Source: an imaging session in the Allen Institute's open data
# A still grating and a moving pattern in mouse visual cortex

For 152 seconds a mouse faced vertical stripes that never moved. Its primary visual cortex kept responding throughout, but the responding neurons kept changing. Activity slid slowly from one group of cells to the next, jumped to another group, and jumped back. Under horizontal stripes, activity mostly stayed with one group. The likeliest explanation is that these neurons register exactly where the stripes fall on the retina, and that the eye moves mainly sideways.

A second process set the strength of the response. Every few seconds it swelled, often just before the mouse licked, and in the pauses it often sank into a rhythm of about four cycles per second. So a constant image produced two kinds of variation: in which cells fired, and in how strongly they fired.

## The circuit and the task

Primary visual cortex (V1) receives the retinal image through the thalamus, chiefly in layer 4, which passes it up to layers 2 and 3. Layer 1, at the surface, holds a sparse population of inhibitory neurons. Many V1 neurons prefer one orientation of edge. Those called simple cells also need light and dark to fall in particular places, a property known as spatial phase.

This session followed 2,811 neurons in one head-fixed, 15-week-old male mouse for an hour. They lay in eight planes, 37 to 303 µm deep, in a column 400 µm wide, each imaged 9.5 times per second. The calcium indicator, jGCaMP8s, was concentrated in cell bodies and expressed in excitatory and inhibitory neurons alike. Responses below are percentage changes in its fluorescence.

The mouse was at the first stage of learning to report visual change. A static grating stayed on the screen until it switched between vertical and horizontal (taking the recorded angles in their usual sense), and a prompt lick then earned water. There were 198 switches, nine of them rewarded regardless. Each orientation came in two versions, rotated 180° from each other, which probably swapped the black and white bars.

Premature licks postponed the next switch, and at first this mouse began a bout of licking about every 2.9 seconds. Its impatience turned the task into an experiment on prolonged viewing. It rocked its running wheel but almost never ran. No eye or pupil measurements were available.

## Under vertical stripes, activity travels around a ring

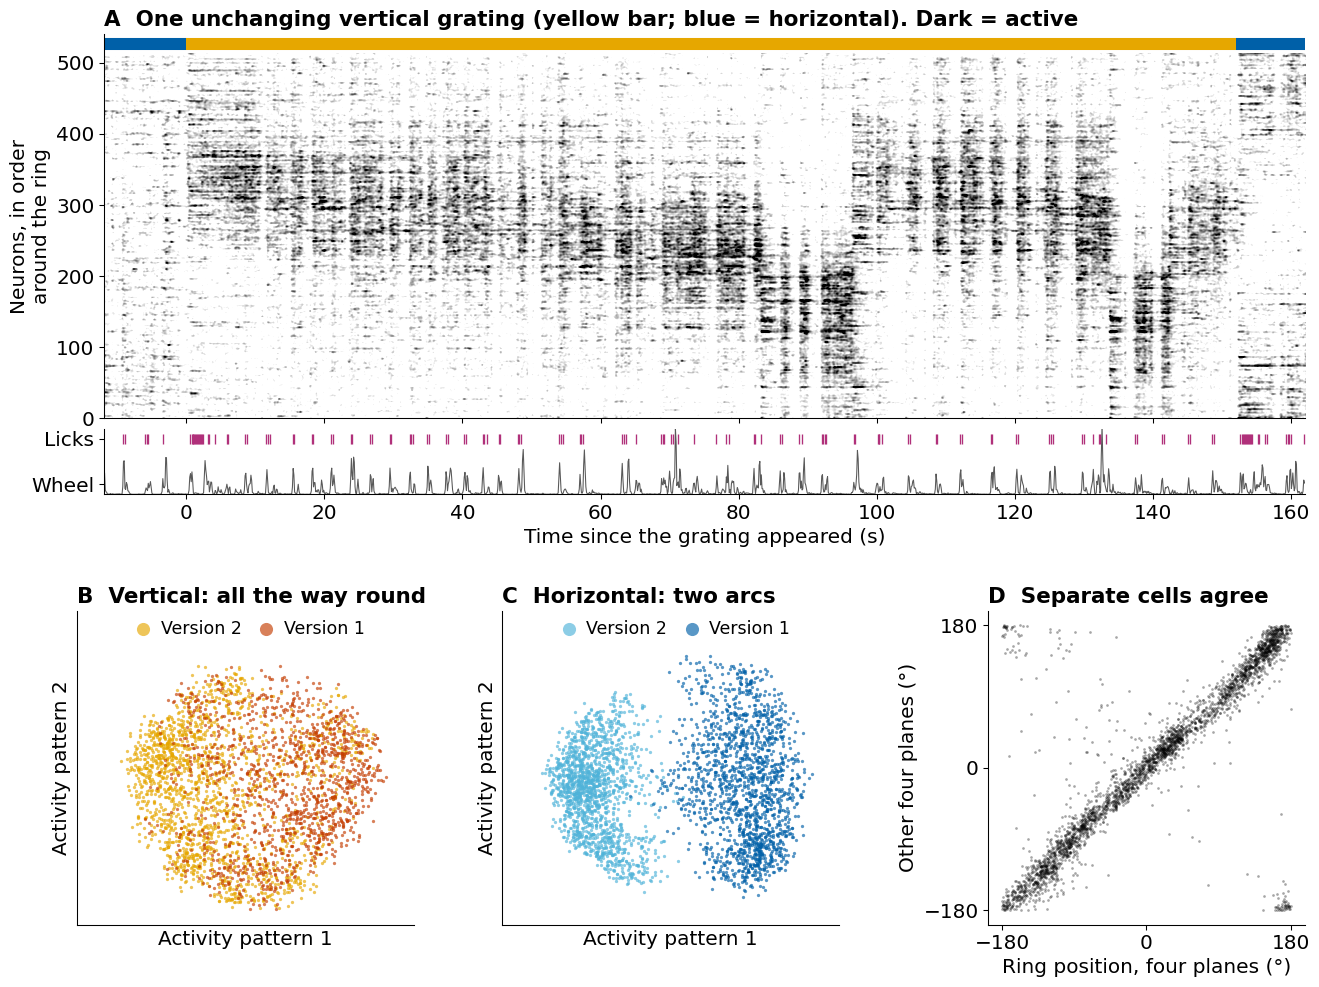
The two horizontal gratings recruited largely different neurons. One strongly drove 203 cells and the other 286, with only 46 in common. The population distinguished them in more than 99% of half-second samples. For these cells, orientation alone was a poor description of the stimulus.

The two vertical gratings could be told apart only 77% of the time, because each evoked a whole family of patterns. The cells involved can be ordered in a circle, with neighbours on the circle tending to fire together. At any moment one sector is active (panel A). Each vertical grating favoured one side but could activate any sector (B, where each dot is half a second and direction from the centre gives the active sector). Horizontal stripes engaged a second ring, made largely of other cells, on which each version kept to its own arc (C). The ring is an ordering by activity: cells side by side in the tissue had almost unrelated places on it.

In all, 513 neurons (18%) followed the vertical ring, meaning that the position signalled by cells in other planes predicted over a tenth of their variance under vertical stripes. None did so when the timing was scrambled. A typical ring cell responded over a third of the circle. Ring position explained a median 16% of its variance, and the version on the screen only 1%. Two separate sets of planes agreed on the position to within a median 8°, against 91° by chance (D).

The active sector moved in two ways. It jumped 106 times, or 4.3 times per minute, typically by a quarter turn and within about 0.2 seconds. The horizontal ring made only about 0.7 jumps per minute. Between jumps the vertical pattern crept, at 1–2° of the ring per second. The creep ran in the same direction in 11 of 12 stretches lasting over 20 seconds, though shorter stretches showed no consistent direction.

Eye movements would explain most of this. Head-fixed mice make rapid, mainly horizontal eye movements of about 10–20°, which accompany attempts to turn the head (Meyer et al., 2020, Current Biology). A sideways shift carries vertical stripes across a receptive field but leaves horizontal stripes nearly unchanged. Because stripes repeat, phase-sensitive cells would take turns in a closed cycle. In keeping with this, jumps came 5.2 times per minute when the wheel was moving and 1.3 when it was still. If the stripes repeated every 25°, as in the published protocol (Garrett et al., 2020, eLife), and one turn of the ring is one repeat, a typical jump implies a gaze shift of at least 7°.

Movement of the brain is an unlikely cause. Focus shifted by no more than 1.5 µm from start to end. With population-wide swings set aside, ring neighbours that correlated at 0.21 under vertical stripes correlated at only 0.03 under horizontal ones. The ring survived full removal of the glow from surrounding tissue, and jumps were unrelated to the task's trial restarts.

Gaze nevertheless remains an inference, and it may not explain everything. The two horizontal patterns also crept, more slowly and in no consistent direction. Small vertical drifts of the eye could do that, but so could adaptation or arousal.

## Deeper cells hold the image, shallow cells mark its change

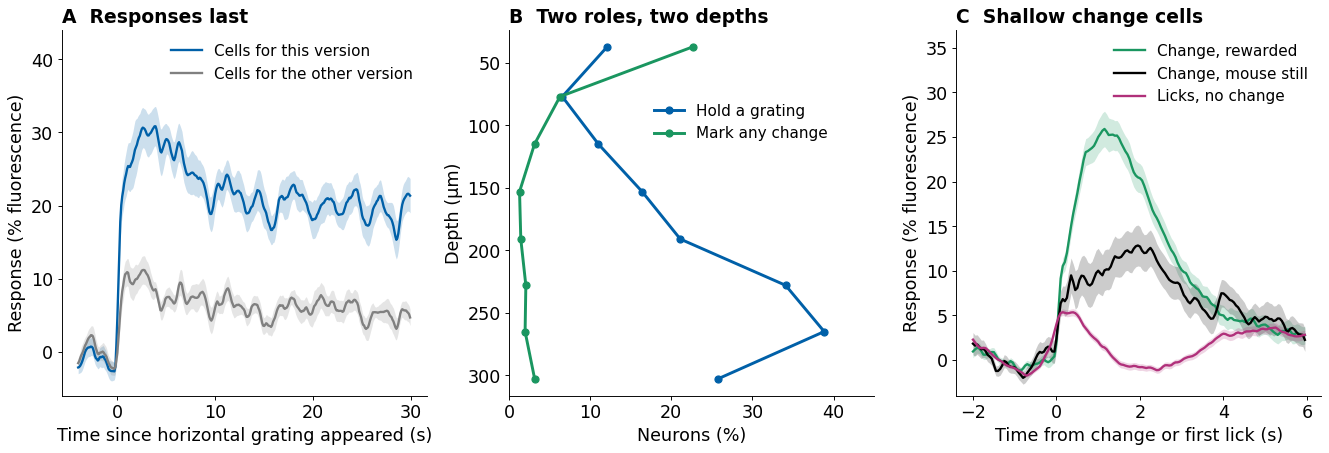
Responses to a still image lasted a remarkably long time. About three-quarters of neurons had some preference among the gratings. Some 636 (23%), called grating cells here, were at least 10% brighter under a preferred grating than under the other orientation. In the 15 horizontal presentations longer than 30 seconds, their response in the last ten seconds was still 68% of its initial size (95% interval 55–87%). In the four longer than a minute it was 51%.

Those figures depend on which cells are counted. Over the 15 presentations, cells that typically responded in the first three seconds kept only half their response, whereas those typically active at the end of a presentation lost none. Cells belonging to the other version stayed much weaker throughout (panel A). The population gave the correct orientation in 99.7% of half-second samples, with no loss after a minute.

Grating cells made up 36% of neurons at 228–265 µm but only 9% at 77–115 µm (B). Ring cells were still more concentrated, at 35% against 4%, and that gap remained among cells with similar recording noise. The first response came from a slightly shallower band. The opening volley reached half height about 45 ms after a switch at 153–228 µm, against 65–75 ms in the planes above and 70–100 ms in those below.

Early, sustained, phase-specific activity is what cells close to the thalamic input should show. The match is only partial, since the plane richest in grating cells, at 265 µm, was the slowest, and the layer boundaries were not verified. Small eye movements may keep refreshing the input. The upper layers may be quieter because a screen-filling pattern recruits strong inhibition from the surround, but that is a guess.

A smaller population signalled that something had happened. These 88 change cells responded to switches in either direction and then subsided while the new grating stayed on. No cell behaved this way at arbitrary times. They included 15 of the 66 neurons at 37 µm (23%), presumably in layer 1, against 6% at 77 µm and 1–3% deeper, although the crowded planes below 115 µm still held about half of them. Individual cells in the top plane took from a tenth of a second or less to over a second to reach half their peak, so together they stretched out an instantaneous event.

The 35 cells in the top three planes that responded this way on rewarded trials averaged 22% between 0.5 and 2.5 seconds after a switch (C), or about 18% on trials not used to pick them. They still gave 11% on 44 switches when the mouse neither licked nor moved the wheel, though five cells supplied half of that and the typical cell gave 5%. Licking without a switch brought a brief 5% rise but under 1% in the same window, and ring jumps gave 5%. They therefore respond to the visual event, and more strongly when it leads to action and reward.

In auditory cortex, layer 1 interneurons deliver prolonged inhibition to the dendrites of pyramidal cells, and their responses change with learning (Abs et al., 2018, Neuron). The shallowest change cells could play a similar part, adjusting dendritic input for a few seconds after an important event. Their cell type was not determined.

## The response swells with licking and sinks into a rhythm

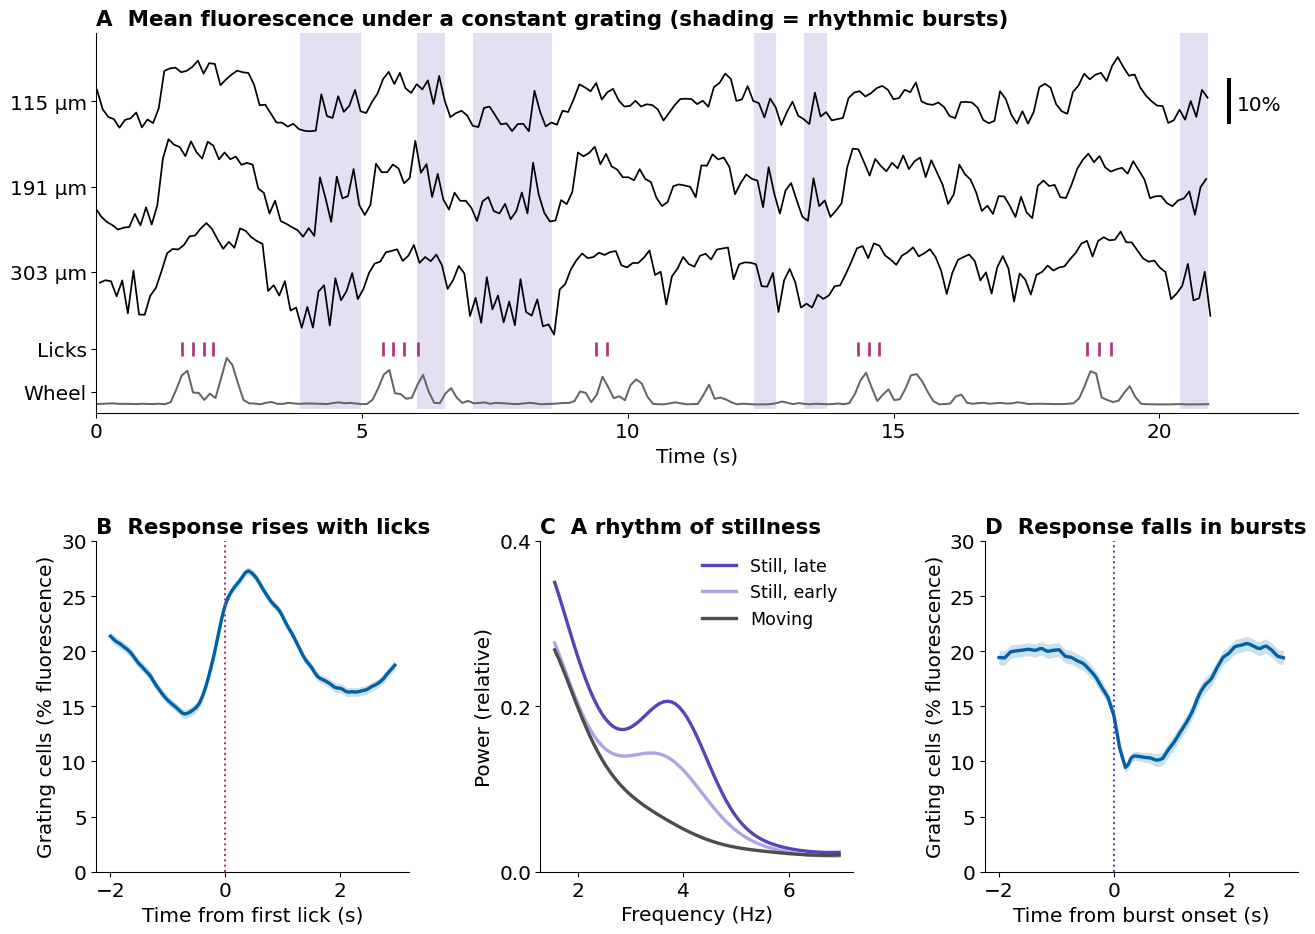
Across 594 unrewarded bouts of licking, with nothing changing on the screen, 72% of neurons became more active and 1% less. Some of that is shared glow from surrounding tissue, but 56% still rose when it was fully removed. The response of the grating cells climbed from 17% in the preceding lull to 26% (panel B). Their lead over cells preferring the other orientation grew by a third, so the visual signal itself became stronger.

The population was halfway through its rise 0.2 seconds before the tongue touched the spout, and about 0.15 seconds ahead of the wheel. That order argues against image motion or sensory feedback from the lick. Nor did the swings require licking. They were just as large during about four minutes of scattered stillness. They came irregularly, mostly two to seven seconds apart and typically four. A plausible reading is that surges of arousal raise visual gain and often release a lick. Unrecorded movements of the face could also contribute.

In the troughs, the column often began to oscillate at 3.7 Hz (A and C). There were 330 such bursts, with a median length of 0.84 seconds. They filled 18% of the time when the mouse was still and 2.5% when it was moving. Their amplitude grew fourfold from 77 to 303 µm, and on average the waves reached the middle planes about 15–20 ms before the top two. That resembles the order of the visual response and is hard to explain by the tissue shaking.

During a burst the grating cells' response halved, from 20% to 10% (D), whereas stillness without a burst left it at 15%. Part of the fall was common to all cells, and their lead over the other cells shrank by only 30%. The content survived. The correct orientation's cells stayed ahead in more than 99% of frames, and the ring emerged from a burst a median 9° from where it had entered.

Other studies describe a 3–5 Hz rhythm that lowers the responsiveness of mouse V1 neurons (Einstein et al., 2017, Journal of Neuroscience) and tie it to the loop between thalamus and cortex (Nestvogel and McCormick, 2022, Neuron). These bursts are probably the same phenomenon, perhaps with steady thalamic drive giving way to brief volleys. Here they intruded even between the licks of a mouse that was working for water.

Unexpectedly, the rhythm depended on the picture. Bursts occupied 12% of the time under vertical stripes and 5.5% under horizontal ones, with similar wheel movement, and the difference held both early and late in the session. This session does not reveal why.

## V1 registers the changes that the mouse ignores

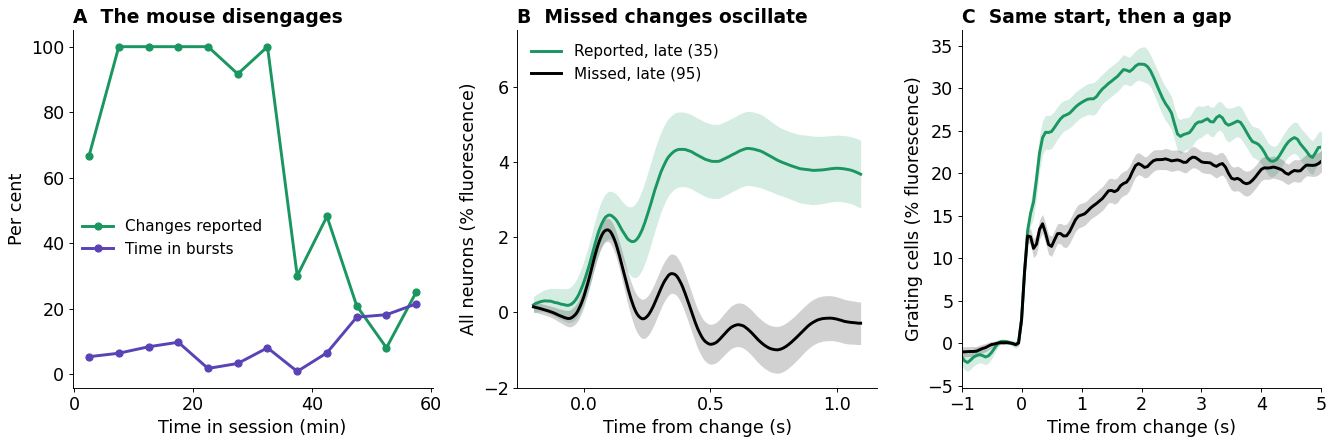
For 35 minutes the mouse reported 56 of 59 switches, although its habitual licking alone would have caught about two-thirds. Then its licking dropped abruptly and it reported 35 of the remaining 130, against about 11% by chance (panel A). That late period allows reported and missed switches to be compared.

The first response was nearly the same in both. A single imaging frame, taken 40–150 ms after the switch, revealed the change and the new orientation on 88 of 95 misses and 33 of 35 reports. It gave only 2 false alarms in 396 moments without a switch. The grating cells initially rose by 11% on misses and 12% on reports, a difference within noise.

The responses then parted (C). At 0.2–0.4 seconds they stood at 21% on reports and 13% on misses, ahead of the typical lick at 0.62 seconds. At 0.5–1.5 seconds they were 28% and 15%. After a reported switch the population stayed up. After a miss it fell back and oscillated, with peaks at 0.10, 0.35 and 0.61 seconds, matching the period of the spontaneous bursts (B).

It is tempting to blame the rhythm for the misses, but two observations resist that. Neither the rhythm's strength nor mean activity just before a switch predicted the outcome. And performance dropped about ten minutes before the bursts increased: they took up 6% of the first 35 minutes, 4% of the next ten, and 18% of the last fifteen. When they did increase, however, reports halved again, from 40% to 19%, so the rhythm may mark a deeper stage of disengagement.

Since activity also rises before spontaneous licks, the stronger response on reported trials may simply reflect preparing to act. V1 held the necessary information on nearly every miss, so the failure probably lay in acting on it, perhaps because thirst was waning.

Over the hour, the population's opening volley did weaken, from 4.7% in the first quarter to 2.2% in the last. Sustained responses fell less, from 28% to 24% for horizontal stripes and from 25% to 16% for vertical ones. Habituation and falling arousal cannot be separated here.

## A few cells prefer a screen without stripes

For about 20 seconds at each end of the session there was no grating, and the screen was presumably blank. Mean activity was then lower, at 3–5% above baseline against 6% under gratings. Ring neighbours were essentially uncorrelated (0.01), so this brief sample gives no sign that the circuit generates the ring by itself.

A small group did the opposite of the majority. Thirty-two neurons, spread over all depths, were strongly active in both blank periods, where chance would rarely give more than 13. They averaged 63% above baseline without a grating and 9% with one. A wider group of 118, recognised from the opening blank alone, rose from 7% to 24% when the stripes vanished an hour later. These cells appear to be suppressed by contrast, perhaps through inhibition that lasts as long as the grating does.

## What this column suggests

In this one mouse, early in training, V1 kept a lasting and detailed record of a still image, mostly in its deeper recorded planes, while a few cells, commonest near the surface, flagged changes. Internal state scaled that record from second to second and left its content largely intact. Much of what would look like noise across repeats of the same vertical grating was an orderly signal shared by hundreds of neurons. If that signal is gaze, the circuits that read V1 face a real problem in this task: they must answer when the stripes rotate, yet ignore the turnover of active cells that the animal's own eyes cause several times a minute.

